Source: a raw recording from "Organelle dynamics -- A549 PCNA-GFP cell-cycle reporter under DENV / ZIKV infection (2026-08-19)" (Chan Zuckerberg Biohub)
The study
Live A549 human lung adenocarcinoma cells, endogenously tagged with PCNA-GFP, were left uninfected (well B2) or infected with Dengue (B3) or Zika virus (B4) at MOI 5, with 25 fields per condition and 70,000 cells seeded per well. They were imaged in 3D on the mantis correlative label-free and light-sheet microscope. The collection allows a cell-cycle reporter to be compared across conditions.

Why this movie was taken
It is one Zika field from well B4, not selected for what it shows, and may be uneventful. Left: PCNA fluorescence (white), a reporter of DNA replication foci in S phase. Right: label-free phase of the same field, one plane. There are 67 frames, 30 min apart, from 5 h to 38 h after infection; 0.227 µm per pixel. Fluorescence is a projection that may not span the cells' whole depth, shown with gamma 0.55; the brightest parts can saturate. Bleaching, drift and focus are uncorrected. No channel reports which cells are infected. Fields of one well can overlap, so they are not independent replicates.

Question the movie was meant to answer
No specific question is stated. Neutrally: how do the PCNA signal, the cell cycle and the appearance of cells in a Zika-exposed well behave over this period, and do they differ from other conditions?

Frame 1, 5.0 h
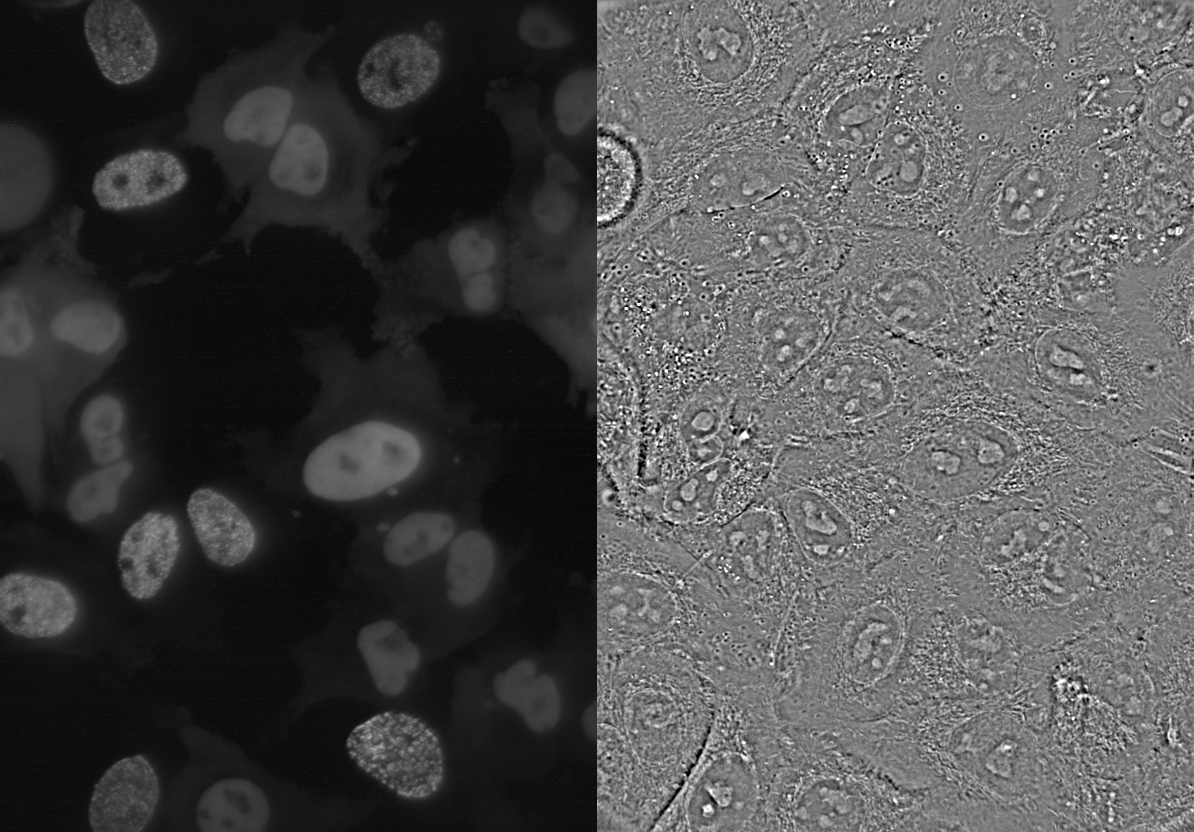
These A549 cells form a nearly continuous sheet, and those with visible reporter show their cell-cycle state through PCNA, the ring-shaped clamp that holds DNA polymerases on the template. In S phase PCNA gathers at replication sites as foci; in G1 and G2 it is spread through the nucleoplasm and largely excluded from nucleoli, and when the nuclear envelope breaks down in mitosis it spreads through the cell. Many cells in the phase image have no detectable PCNA signal, so the reporter samples only part of the sheet. Zika virus copies its RNA on remodelled ER membranes in the cytoplasm, so an effect on the nuclear cycle could be indirect, through stress or innate signalling, although in other work the viral polymerase NS5 also enters the nucleus (PMC6953166). The movie can test whether cells keep replicating, dividing and surviving, though nothing marks which ones are infected.

At 5 h the population is asynchronous. About eight nuclei carry PCNA foci, mostly fine speckles throughout the nucleoplasm, an early-to-mid S-phase pattern; the one near the bottom is already coarser. The others are smooth; dim ones with some cytoplasmic PCNA are probably in G1 or quiescent, while the one large, bright, smooth nucleus may be in G2. A rounded cell at the left edge has PCNA spread evenly through it, which suggests mitosis, although detachment is possible. Several nuclei are lobed, which this aneuploid line can show without infection. The phase image shows mostly flat, spread cells with distinct nucleoli, so there is no widespread cytopathic damage yet.

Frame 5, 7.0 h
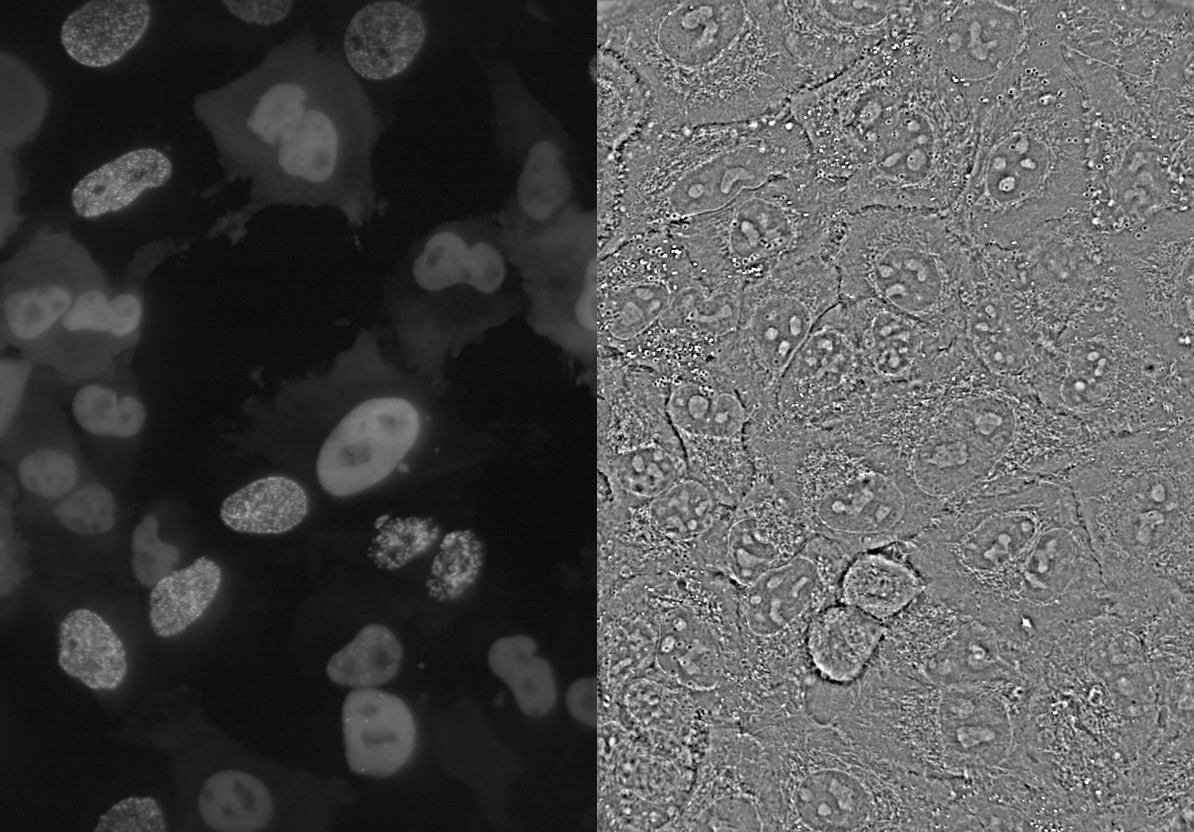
The cell cycle is still running in this Zika-exposed well, with S-phase entry, S-phase exit and division all visible within two hours. Two neighbouring nuclei, smooth until 6.0 h, fill with PCNA foci by 6.5 h as clamps load onto newly fired origins. Their synchrony suggests sisters or one binucleate cell. The large speckled nucleus near the bottom finishes S phase: its foci coarsen by 6.0 h, as late-replicating heterochromatin is copied, then dwindle to a few dots in a diffuse pool, probably G2.

Near the left edge, a cell with PCNA dispersed throughout at 5.5 h becomes two daughters that re-import it into new nuclei by 7.0 h. The earlier rounded edge cell also appears to split, favouring mitosis. At least two more cells divide in phase without detectable PCNA signal. Infection has not imposed a general arrest, though dividing cells could be uninfected.

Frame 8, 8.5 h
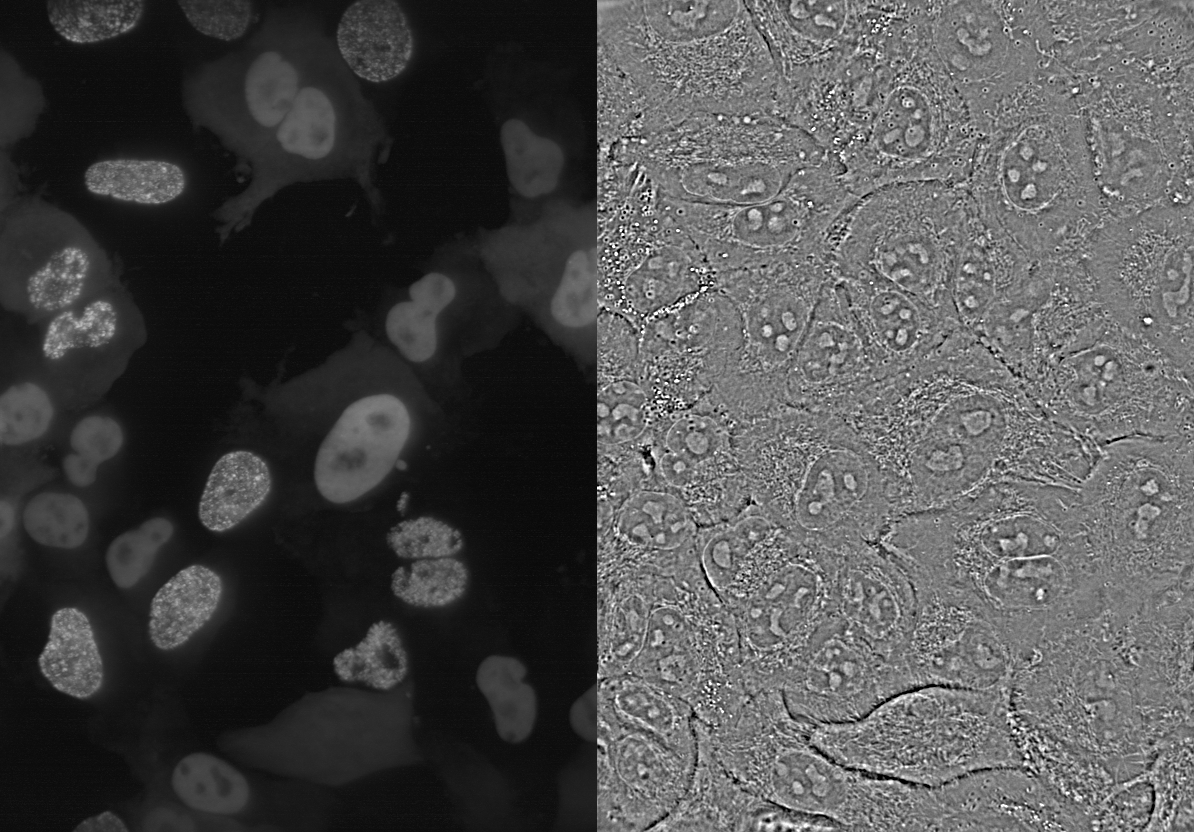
Cells keep entering S phase and reaching mitosis. The nucleus I called G2 loses its last PCNA dots by 7.5 h and stays smooth at 8.0 h. By 8.5 h PCNA fills a spindle-shaped cell with retracting edges, so the nuclear envelope has probably broken down at mitotic entry. That is roughly an hour after visible replication ended, so there is no sign of a G2 block in this cell.

The nucleus above it loads clamps abruptly between 7.0 and 7.5 h. Near the left edge, two adjacent nuclei start in turn, one by 7.5-8.0 h and the other by 8.5 h. Whether they share a cytoplasm is unclear, so they may simply be neighbouring cells on slightly different schedules. The earlier synchronous pair now lies pressed together inside one cell outline, favouring a binucleate cell. A small satellite body beside it also carries foci, probably a replicating micronucleus left by a faulty division; its cause is unknown.

The unlabelled daughters, rounded at 7.0 h, re-spread within 30 minutes, so adhesion recovers normally.

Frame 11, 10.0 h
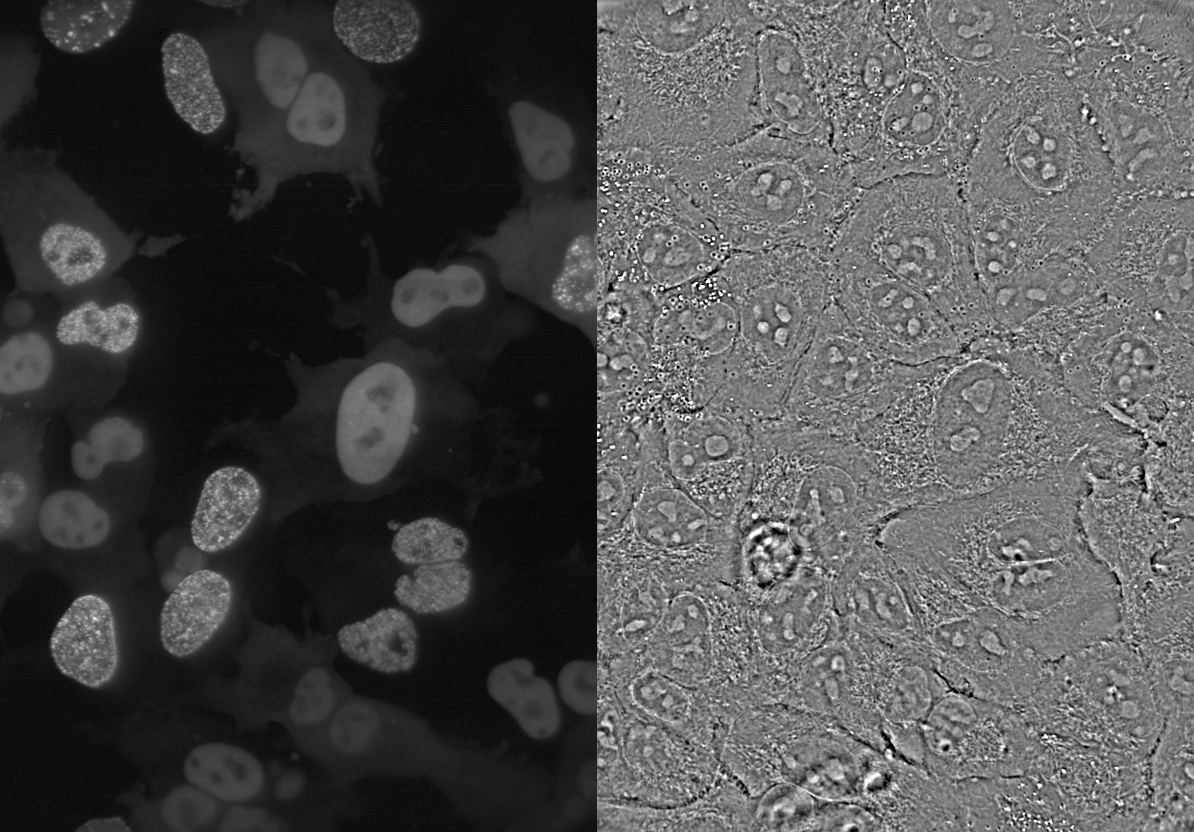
The sheet still replicates and divides, but one PCNA-reporting cell now appears to die. The spindle-shaped cell completes mitosis: it rounds into a thick block at 9.0 h, splits by 9.5 h, and its daughters hold dim, re-imported PCNA by 10.0 h, confirming envelope breakdown. Another nucleus, at the right edge, switches from smooth to speckled by 9.5 h as origins fire. The nucleus at the upper left approaches the end of S phase, its fine foci giving way to a few large late-replicating sites. The left-edge S-phase nuclei now lie in separate cytoplasms, so they are probably neighbouring cells.

By contrast, the lobed, smooth nucleus between two S-phase cells rounds abruptly by 9.0 h, then breaks into small PCNA-containing bodies within a shrunken, granular cell that does not re-spread. This is probably apoptosis, though failed mitosis is possible. A second irregular, refractile mass appears at the bottom edge from 9.0 h and may be another dying or detached cell. Zika could be responsible, but sporadic death could too.

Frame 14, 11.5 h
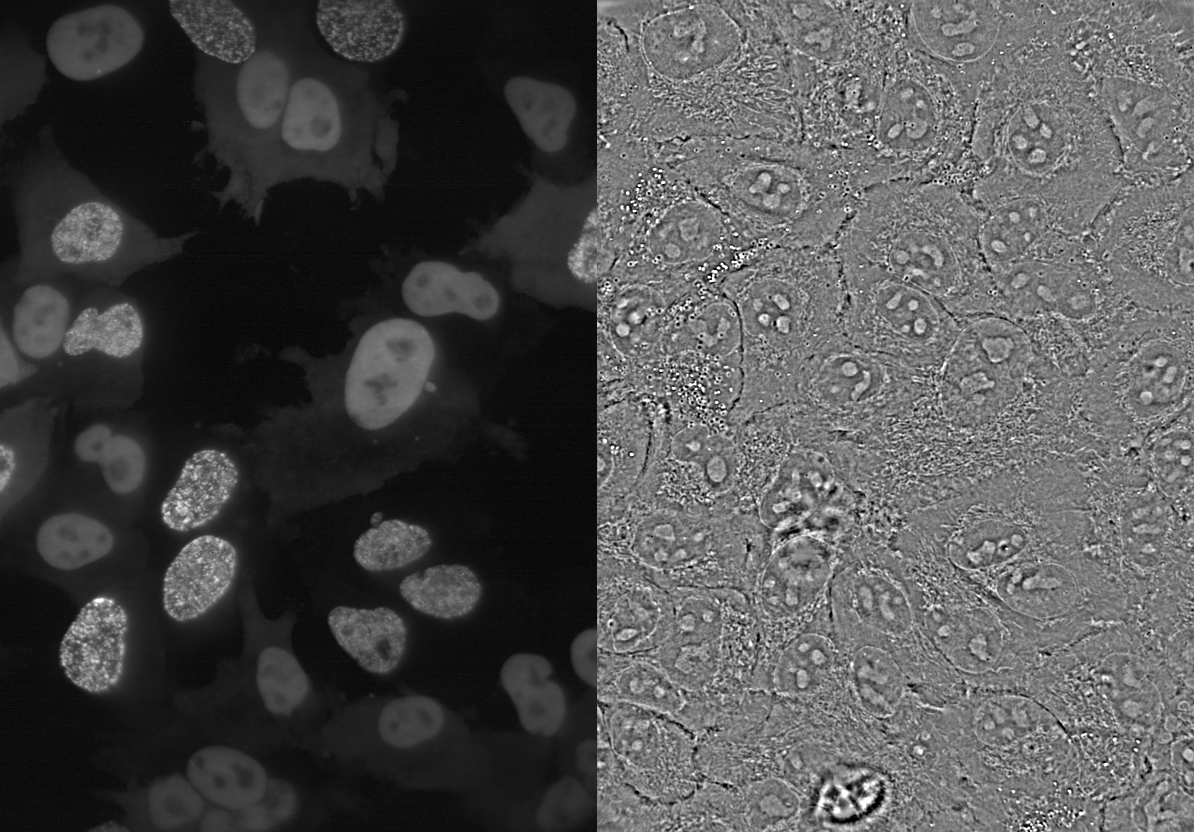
Replication is moving forward on schedule while the dying cell is dismantled. The upper-left nucleus loses nearly all its late-replicating foci by 10.5 h, with only a few pinpoints left at 11.0 h, so it has probably entered G2. In the lower-left nucleus and the upper of the two neighbouring S-phase nuclei, the foci become coarser and brighter. This fits a move toward later-replicating chromatin, much of which lies at the nuclear periphery and around nucleoli.

The spindle-shaped cell's daughters flatten and move apart, with PCNA smooth in their nuclei, probably early G1. The two nuclei I read as binucleate separate but still lie in what looks like one cytoplasm, and the satellite persists.

The dying cell's PCNA bodies vanish by 10.5 h while its granular remains persist, so the protein probably leaked out or was degraded, supporting death over failed mitosis. The refractile mass near the bottom compacts into an oval body and does not re-spread, so it is probably a second dead cell.

The large smooth nucleus has not divided since 5 h, so it may be held in G2 or be a polyploid G1 cell.

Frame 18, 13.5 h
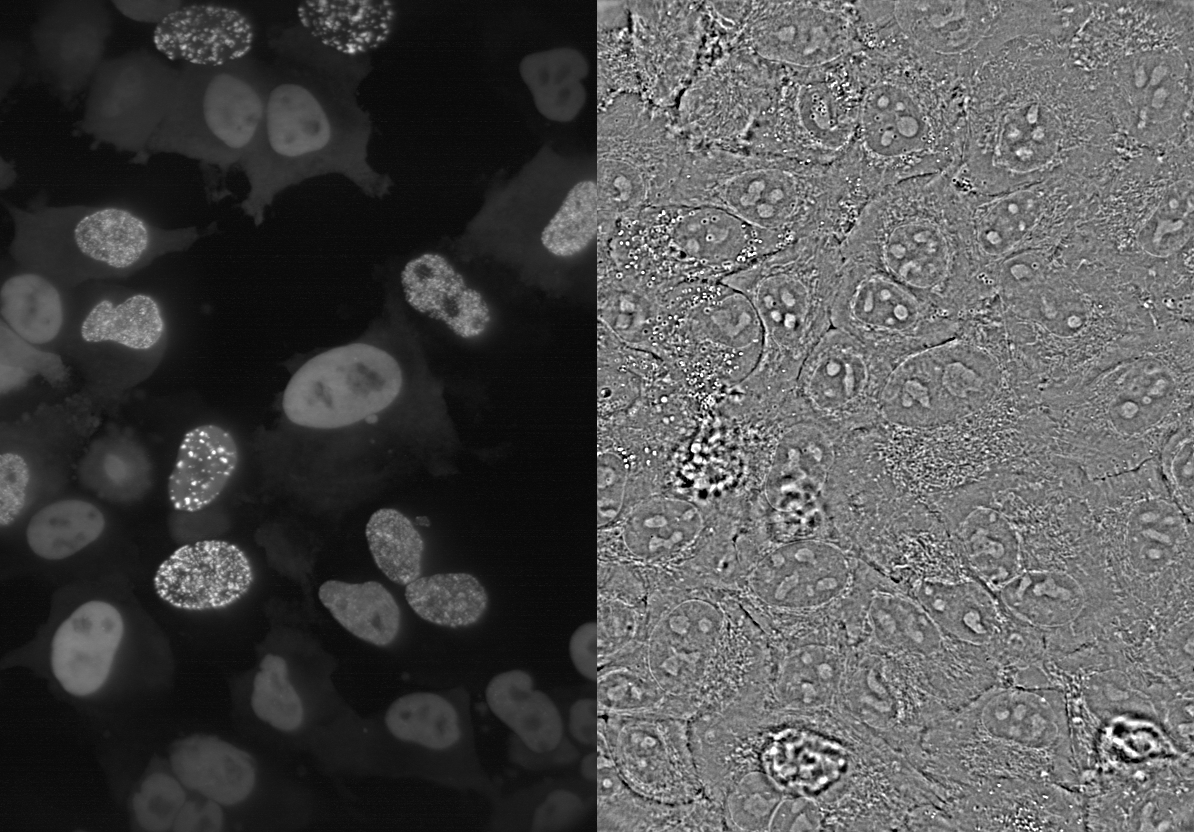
Replication, mitosis and death now proceed side by side. The lower-left nucleus finishes S phase: its dense, coarse foci at 12.5 h fall to a few spots by 13.0 h and are gone by 13.5 h, while the diffuse nuclear signal rises. Clamps are probably being unloaded back into the nucleoplasm as the last domains finish. The nucleus above it reaches this sparse-focus stage at 13.5 h, and the one between them only coarsens. The bilobed nucleus beside the large smooth one enters S phase abruptly between 12.0 and 12.5 h. By contrast, the triangular nucleus that began replicating at 7.5 h fades at 13.5 h, after about 6 h, without passing through a coarse late stage, so its replication may have stalled rather than finished.

The upper-left cell I placed in G2 rounds and disperses its PCNA by 13.0 h, about 2 h after its last pinpoints, then seems to split into two dim daughters.

A non-replicating lobed nucleus shrinks from 13.0 h as its cell becomes granular and PCNA spreads around it, probably apoptosis. Another granular, shrinking cell appears near the lower right at 12.0 h. Death may be increasing, but infection remains unproven as the cause.

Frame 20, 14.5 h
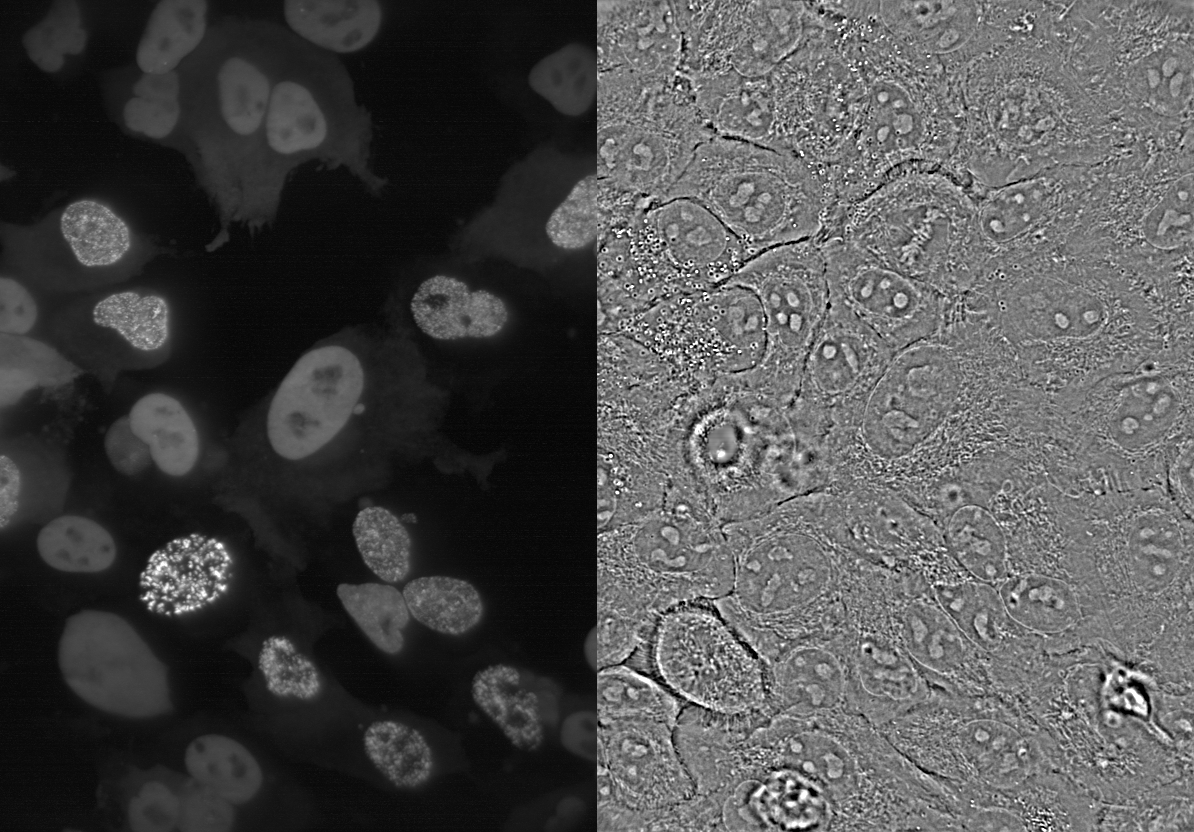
The cycle is turning over quickly, with S-phase entry, S-phase exit and mitosis all within an hour. Three nuclei at the lower right, smooth at 13.5 h, carry foci by 14.0 h as clamps load onto newly fired origins. Two of them are the daughters of the spindle-shaped cell that split at 9.5 h, so these sisters start replicating within the same half hour after a G1 of about 4.5 h. That suggests a timing inherited from their mother, and a short, uninterrupted G1 in this lineage. Meanwhile the nucleus above the coarsening one keeps only pinpoint foci at 14.0 h and none by 14.5 h, and the two nuclei at the top edge also clear theirs.

The lower-left cell, focus-free since 13.5 h, fills with dispersed PCNA as it rounds and pulls back from its neighbours at 14.5 h, so its envelope has probably broken down after a G2 of about an hour. An unlabelled cell near the centre shows a metaphase plate. The upper-left daughters regain dim nuclear PCNA, confirming that division.

The dying left-hand cell turns from granular into a smooth sphere with even PCNA, probably swelling as its membrane fails. No general S or G2 block is evident.

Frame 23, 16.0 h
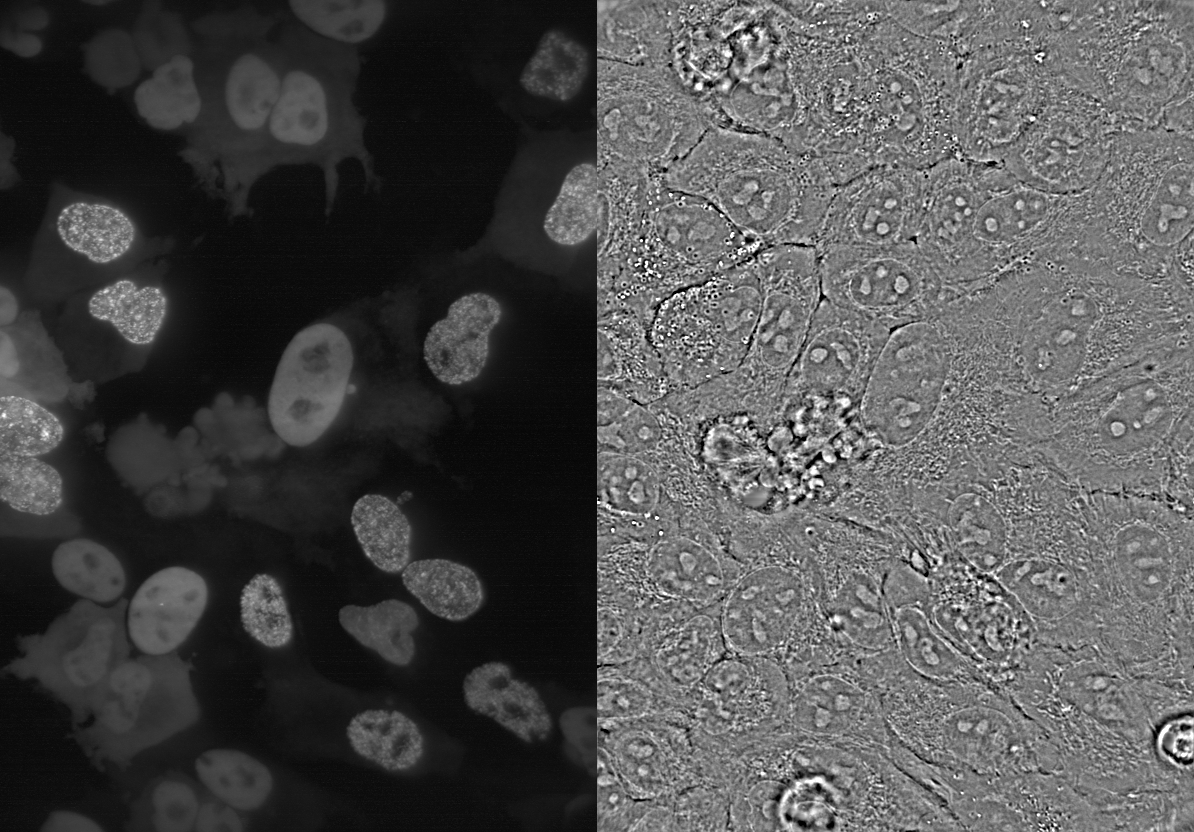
The S-to-M sequence continues quickly, with three PCNA-reporting cells passing through mitosis. The lower-left cell splits by 15.0 h, and its daughters' nuclei have begun re-importing PCNA by 15.5 h, confirming division. The cell above the late-S nucleus, focus-free since 14.5 h, fills with dispersed PCNA by 15.5 h, crossed by a darker band that is probably the metaphase plate excluding it. By 16.0 h it forms two blebbing masses. Cortical blebbing is common in anaphase and cytokinesis, so division is likelier than apoptosis, but nuclear re-import must confirm it. A top-edge cell follows the same path, also about an hour after losing its foci.

The late-S nucleus condenses its foci into discrete spots at 15.0 h, then loses nearly all by 15.5 h as diffuse PCNA rises, consistent with rapid clamp unloading. An upper-right nucleus gains foci by 15.5 h, probably entering S phase.

The swollen dead cell drifts away, its adhesion apparently lost. The large smooth nucleus remains unchanged.

